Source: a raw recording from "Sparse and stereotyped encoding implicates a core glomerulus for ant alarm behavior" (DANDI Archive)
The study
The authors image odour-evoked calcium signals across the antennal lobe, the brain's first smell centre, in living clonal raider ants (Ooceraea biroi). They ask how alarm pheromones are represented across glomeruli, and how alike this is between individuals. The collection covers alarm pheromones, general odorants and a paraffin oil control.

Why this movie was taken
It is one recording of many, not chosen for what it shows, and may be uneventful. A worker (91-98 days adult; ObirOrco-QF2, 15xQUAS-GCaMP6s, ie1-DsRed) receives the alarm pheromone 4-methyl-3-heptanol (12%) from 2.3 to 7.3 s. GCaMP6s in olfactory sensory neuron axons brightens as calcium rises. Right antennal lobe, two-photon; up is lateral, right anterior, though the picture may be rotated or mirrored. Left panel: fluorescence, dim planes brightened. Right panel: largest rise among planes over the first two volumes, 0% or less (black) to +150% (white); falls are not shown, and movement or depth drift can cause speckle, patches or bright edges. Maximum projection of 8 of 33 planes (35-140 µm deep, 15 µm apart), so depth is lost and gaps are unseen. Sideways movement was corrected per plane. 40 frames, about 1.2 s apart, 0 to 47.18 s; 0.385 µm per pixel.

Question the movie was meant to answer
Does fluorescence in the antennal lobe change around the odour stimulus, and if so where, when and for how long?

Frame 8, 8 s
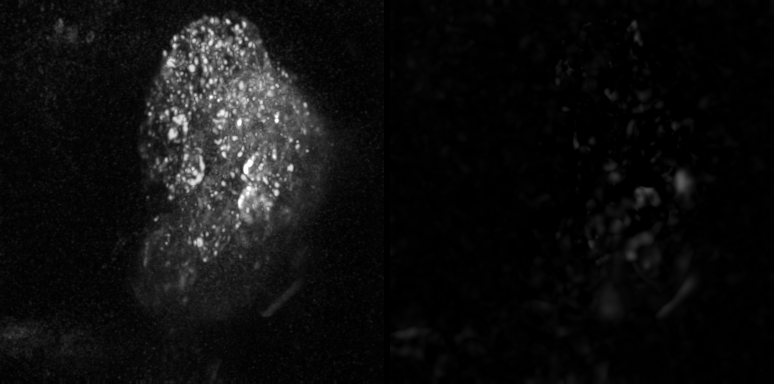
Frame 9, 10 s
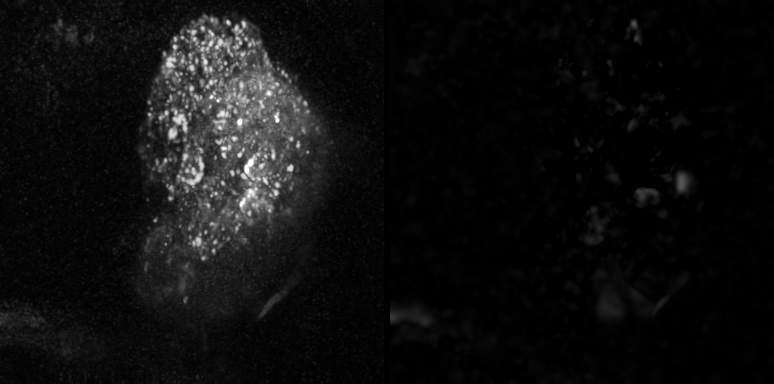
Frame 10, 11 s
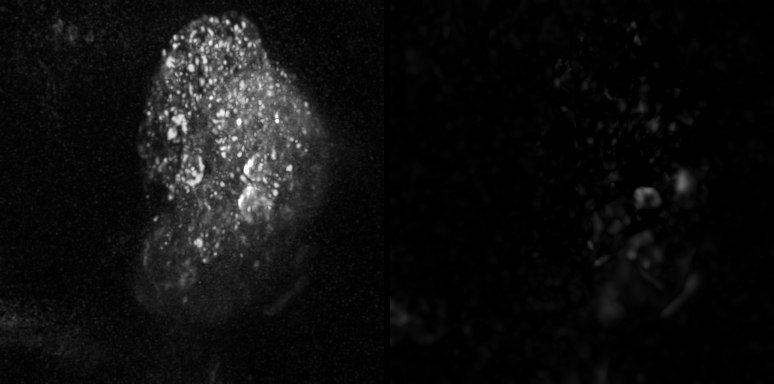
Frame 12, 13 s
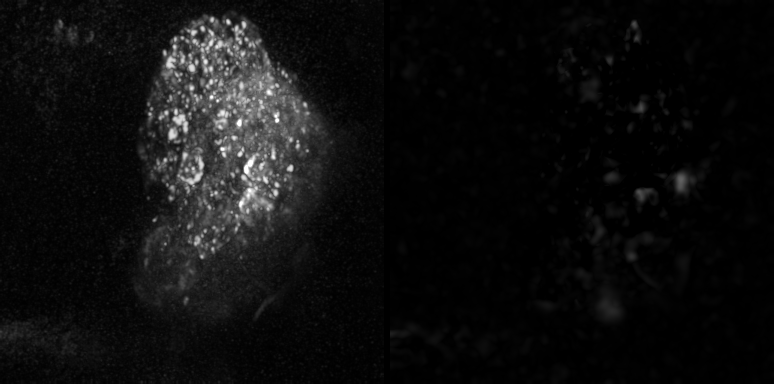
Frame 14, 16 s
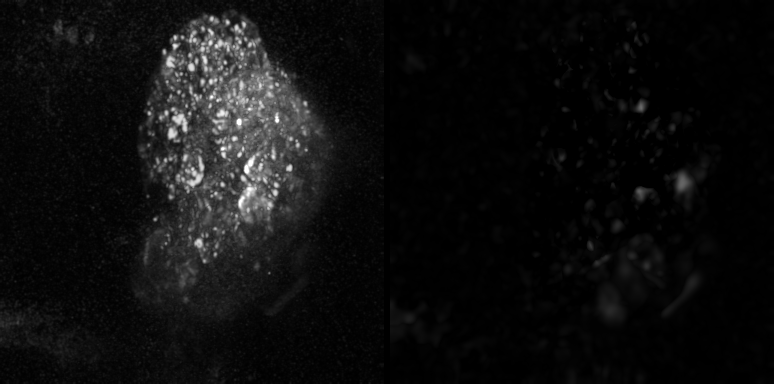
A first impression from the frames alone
One glomerulus-sized site stays elevated far longer than the 5 s pheromone pulse, then fades over about 30 s. Frames show a compact rise beginning at 7 s, a plateau from 11 to 18 s, a step down at 19 s, less than half of plateau by about 30 s and a trace by 47 s, in one place through both phases of the tissue rhythm. Established knowledge: GCaMP6s normally falls noticeably within a few seconds of a brief calcium signal, so sensor decay alone fits poorly. Inference: pheromone lingering at the antenna, continued firing, or slow calcium clearance in terminals could keep an alarm input active. The earlier summary reports closely matching sites in two other recordings from this ant.

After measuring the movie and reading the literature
Alarm smell signal outlasts a five-second puff
In one ant's smell centre, one tiny spot lit up when alarm pheromone arrived and took about 20 to 30 seconds to fade although the puff was set to last five; nobody measured how long the odour stayed, so lingering odour may be the reason.

What could not be tested comes first: no solvent trial, no measured odour course, and no full-depth stack were available, so the cause stays open.

A worker ant received the alarm pheromone 4-methyl-3-heptanol for a nominal 5 s. Near the anterior edge of its antennal lobe one glomerulus-sized spot brightened at 6.0 s, held about 48% until 18 s, fell to half at 31.5 s and to 17% of plateau at the end. None of 2000 random lobe tiles matched its plateau. Its surround stayed at 0-3%, its centre stayed fixed, both phases of tissue movement agreed, and the raw fluorescence shows it too.

Processing could have altered it. The picture is a maximum over 8 of 33 planes and shows rises only, so a slow depth shift could bring another plane forward. Removing lobe-wide drift keeps the rise but shortens the half time to about 24-27 s, though that fit forces the late values down. A fair range is 24-32 s. The single fall at 19 s is not a separate event, and at least one other glomerulus responds.

Across movies, 2 of 5 have a probable match, both in this same ant, 5 and 11 um away. None of the 3 movies from other ants shows this site. One has other slow sites after the ketone pheromone; the two given the same alcohol were empty or near the movement cut-off, with most of their sites fast. The claim therefore covers one ant.

Why it is slow is inferred. The late rise shows that the odour arrives after the nominal start, and the related methods describe a vial and valve olfactometer with a 3 s delay. Lingering odour is the largest single candidate, about one in two. Against it alone, sites in the same volume last differently (14.5 against 31.5 s), and the 3% trial lasted longer than the 12% trials. Continued firing or slow clearance could add to it. These hints are weak, with one or two trials per dose.

The source paper was not accessible. The laboratory's follow-up, the nearest paper opened, plots alarm-glomerulus time courses including ants from this dataset and integrates frames 6-40. Prolonged receptor-axon responses are known in flies. What remains new is a duration for one site in one ant. An odour sensor at the antenna plus paraffin oil in the same ant would settle the cause.

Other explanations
1) Sustained receptor-neuron firing after odour offset (about 25%): untested; fits durations that differ between sites in one volume. 2) Slow calcium clearance or sensor saturation in terminals (about 15%): untested; GCaMP6s decay alone is too fast (established knowledge). 3) Depth drift or movement producing or reshaping it (about 8%): drift correction leaves the plateau but shortens the half time to about 24-27 s, so drift may have lengthened the tail; fixed centre and agreeing tissue phases speak against it making the rise. 4) Air-switch or solvent response (about 2%): untested here; the related paper's methods required constant fluorescence to paraffin oil in its own ants.

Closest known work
Nearest opened: PMC11265976. Same species, transgenic line, odours and a whole-record time series of alarm glomeruli; it reports slower decline of 3-hexanone responses in PGb in old ants. Differs: 3% and 48% doses, no explicit persistence claim for heptanol found. PMC5960692 (opened by passages): fly receptor axons with prolonged responses after 10 s pulses checked by photoionisation detector, though most positive responses were back to baseline within its 20 s record. Search summaries only, not opened: PMC11449909, PMC3226658, PMC2841603. Left as new: only the numbers for one site in one ant at 12% heptanol.

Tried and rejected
Bleaching as cause (tissue falls only 11%). Tissue rhythm as cause (both phases agree). Random noise (0 of 2000 tiles). Identical position in all three recordings of this ant (rejected: 4.6 and 11 um offsets). Late-rising site (107,250) set aside as probable drift. The fits for the other two recordings were poorly constrained and not used. First search in the other 12% ants gave only movement-like or baseline-high traces. A later filter gave 0 and 13 sites there, so it does pass movement and its counts are not counts of glomeruli. It also passes fast cases, so it is not blind to them.

